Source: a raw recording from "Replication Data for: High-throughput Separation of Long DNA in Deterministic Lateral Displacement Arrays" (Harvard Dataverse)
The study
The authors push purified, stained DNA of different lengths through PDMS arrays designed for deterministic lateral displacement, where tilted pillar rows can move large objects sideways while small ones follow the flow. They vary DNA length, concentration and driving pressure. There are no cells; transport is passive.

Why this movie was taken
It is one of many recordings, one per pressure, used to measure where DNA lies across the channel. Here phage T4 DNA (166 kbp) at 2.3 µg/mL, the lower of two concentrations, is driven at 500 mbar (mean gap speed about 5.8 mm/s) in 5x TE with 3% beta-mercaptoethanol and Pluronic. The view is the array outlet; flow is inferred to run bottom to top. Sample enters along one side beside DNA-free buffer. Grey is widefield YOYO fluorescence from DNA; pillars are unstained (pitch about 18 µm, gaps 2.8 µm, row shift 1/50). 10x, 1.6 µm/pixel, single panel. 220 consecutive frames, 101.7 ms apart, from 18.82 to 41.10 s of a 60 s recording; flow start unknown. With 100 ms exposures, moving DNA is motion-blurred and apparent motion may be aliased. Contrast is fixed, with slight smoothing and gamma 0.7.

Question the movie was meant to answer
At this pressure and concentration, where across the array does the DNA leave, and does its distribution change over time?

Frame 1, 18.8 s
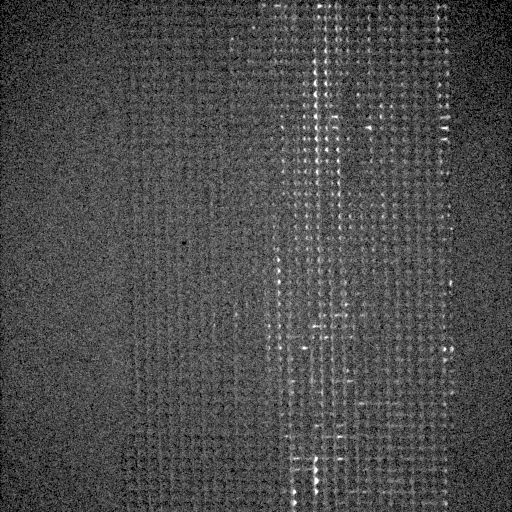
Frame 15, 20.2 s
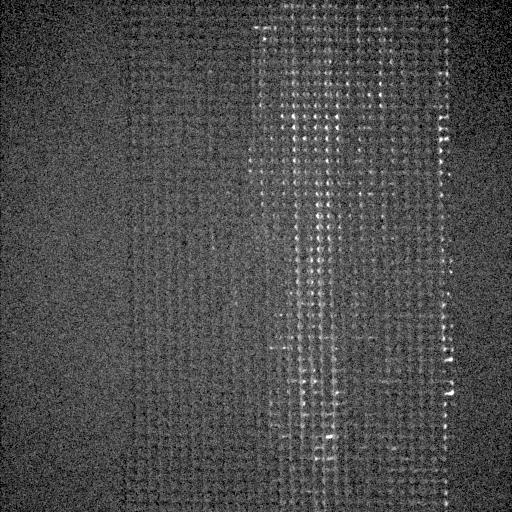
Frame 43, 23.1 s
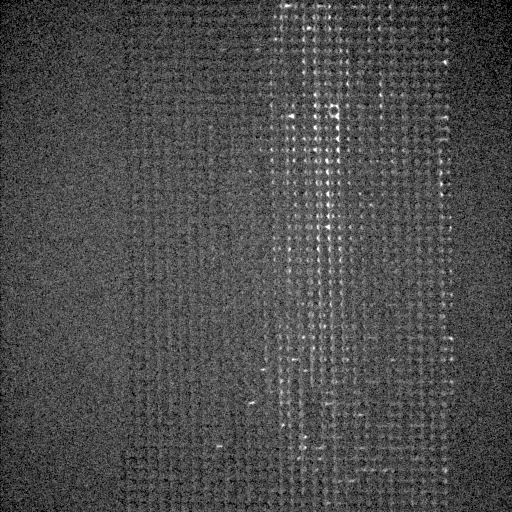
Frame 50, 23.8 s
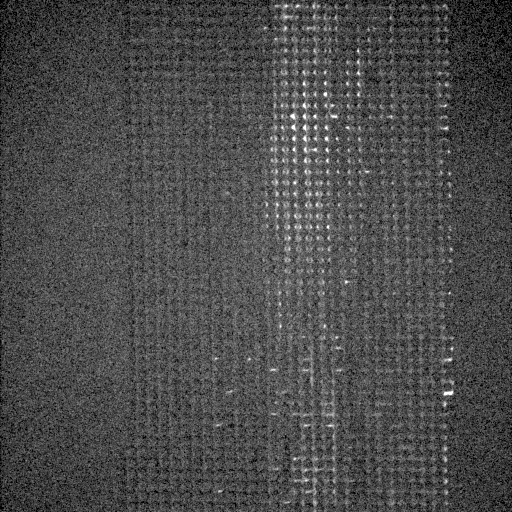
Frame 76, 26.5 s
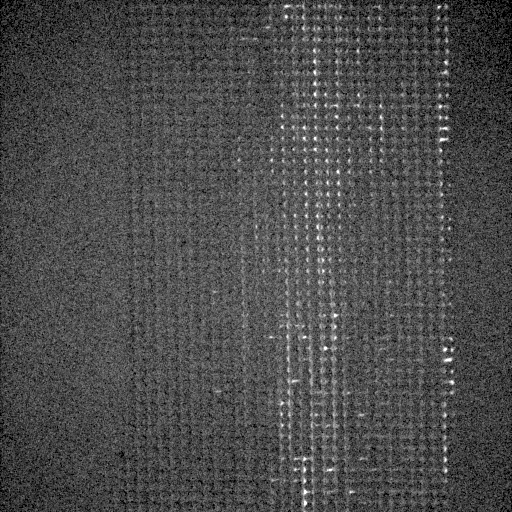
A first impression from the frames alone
DNA retention recurs along one pillar row and at nearly the same row on the boundary, which suggests a row-wide cause. Seen: a pillar in this row is outlined or dashed at 22.0, 23.1, 28.3-29.3, 37.7-37.8, 39.8 and 41.1 s, and a partner about four lanes away lights too. At 35.9 and 34.7 s several lanes carry bright wedges in or next to this row. Fixed boundary dashes sit only one or two rows upstream. Notes treated the pillar and the boundary as separate local catches. Inference: a shared cause along the row, such as a mask-stitching or replication step, a local gap change or a row-period flow effect, would explain lanes that do not touch lighting at the same height. Repeated extinction and relighting favours catch and replacement over one stuck strand.

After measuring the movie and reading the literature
A few sticky pillars, not a sticky row
DNA repeatedly lights up at three pillars near the same row by the outlet, but most of that row looks ordinary and the side wall lights up at many heights, so in this one movie there is no good evidence for a cause acting along the whole row.

What could not be tested comes first: no empty-array image, second cast or repeat at 500 mbar is available, so the cause of the catching is unknown. One other movie shows the same place, and the band sites are not hot there.

Long DNA pushed through a pillar array can snag. The first reader saw an outlined pillar near the outlet, a bright partner four lanes away and wall dashes at nearly the same height, and proposed a cause running along the row.

The bright places are real. The outlined pillar and its partner stand 29 and 11 sigma above the same lane in nearby rows, and the strongest site is lit in 70% of frames at one threshold, 53-84% at others. They persist in both halves of the movie, appear in single frames and involve little saturation, so averaging or display scaling is an unlikely source. The 22 s excerpt cannot say when they began.

The row is mostly ordinary. In each gap row flanking the outlined pillar, 2 of 16 lanes exceed 5 sigma, three pillar sites in all. Without them the pair ranks 17th of 35 by mean. Lanes do not brighten together and coincidences match a time-shift null. The wall match is weak: nine wall rows are hot and 61% of rows lie within two of one.

Some measures lean the other way. The pair's median ranks third of 35, p=0.04 if named in advance, 0.74 after allowing for the search. Row 9 alone has the highest normalised median. An added excess in 5% of frames would be plain, but 2% would not survive the search correction. So a strong row-wide cause is rejected for this movie; a very weak one is not. Hot cells also cluster over rows 8-13 (p=0.003-0.10), though not once touching cells are merged (p=0.11-0.83).

At 100 mbar none of the four band sites is hot, despite DNA in those lanes, whereas two wall rows repeat. Speed, stream position and recording time differ, so this does not show a speed effect.

The best account, inferred, is separate local snags where T4 strands are briefly held or stretched across the flow. Nearly memoryless light cannot separate a succession of strands from one fluctuating strand.

The nearest opened paper is the source: it describes transverse stretching and blobs between rows, but no fixed hot pillars in the parts read. Related work notes DNA build-up between pillars and visible fabrication defects. What remains is an ordinary device detail.

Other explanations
1. Row-wide cause (stitching, replication step, row-period flow): about 5%. For: two of the strongest band sites share a gap row; the pair of gap rows has a slightly high median (p=0.04 named in advance). Against: p=0.74 after search, most lanes ordinary, no timing correlation, not seen at 100 mbar. A very weak effect is not excluded.
2. Regional patch over rows 8-13: about 13%. For: hot cells cluster in a five-row window (p=0.003 at 8 sigma, 0.007 at 5 sigma, 0.10 at 3 sigma), and wall rows 10-12 are hot. Against: p=0.11, 0.19 and 0.83 once touching cells are merged; chosen after the fact.
3. Display, noise or averaging artefact: about 2%. Against: fixed place, both halves, visible in single frames, saturation 0.05%.
The wall may have its own cause, such as a wall gap that changes with the array tilt (inferred, untested).

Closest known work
Nearest: PMC9611613 (opened in large part). Same device and DNA; describes transverse stretching and blobs between rows for moving molecules. What is left: fixed hot pillars at 500 mbar, a device detail.
PMC10893274 (passages): DNA mass builds up and sheds in vortices and stagnation zones between pillars in quadratic arrays; a caption notes visible fabrication defects, including a bright ring. Different arrays; a general flow state, not particular pillars.
PMC10603618 (passages): vortices and depleted zones between pillars in concentrated lambda DNA; not dilute T4, not site-specific.
PMC11506467 (not opened, search abstract only): boundary correction in DLD for cells.

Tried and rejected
Row folding, medians across lanes, traffic normalisation, paired rows, event rates, cross-lane correlation, time-shift coincidence, lane-shift permutation and merged sites gave no row that survives allowing for search. Not possible here: high-magnification images of the empty array, gap measurement, a second cast, and a repeat at 500 mbar. Pillar-shape comparison is confounded by the DNA light. Lane-wide dash events do occur far upstream (rows 26-43, median lane up to 3.2% of frames; similar zone at 100 mbar), so the event measure can see lane-wide effects; not pursued, and focus could cause it. Edge rows were left out of the ranking. Sigma values change with normalisation ((10,19): 29 in a check-22 per half); the ordering of the outlined pillar first does not.

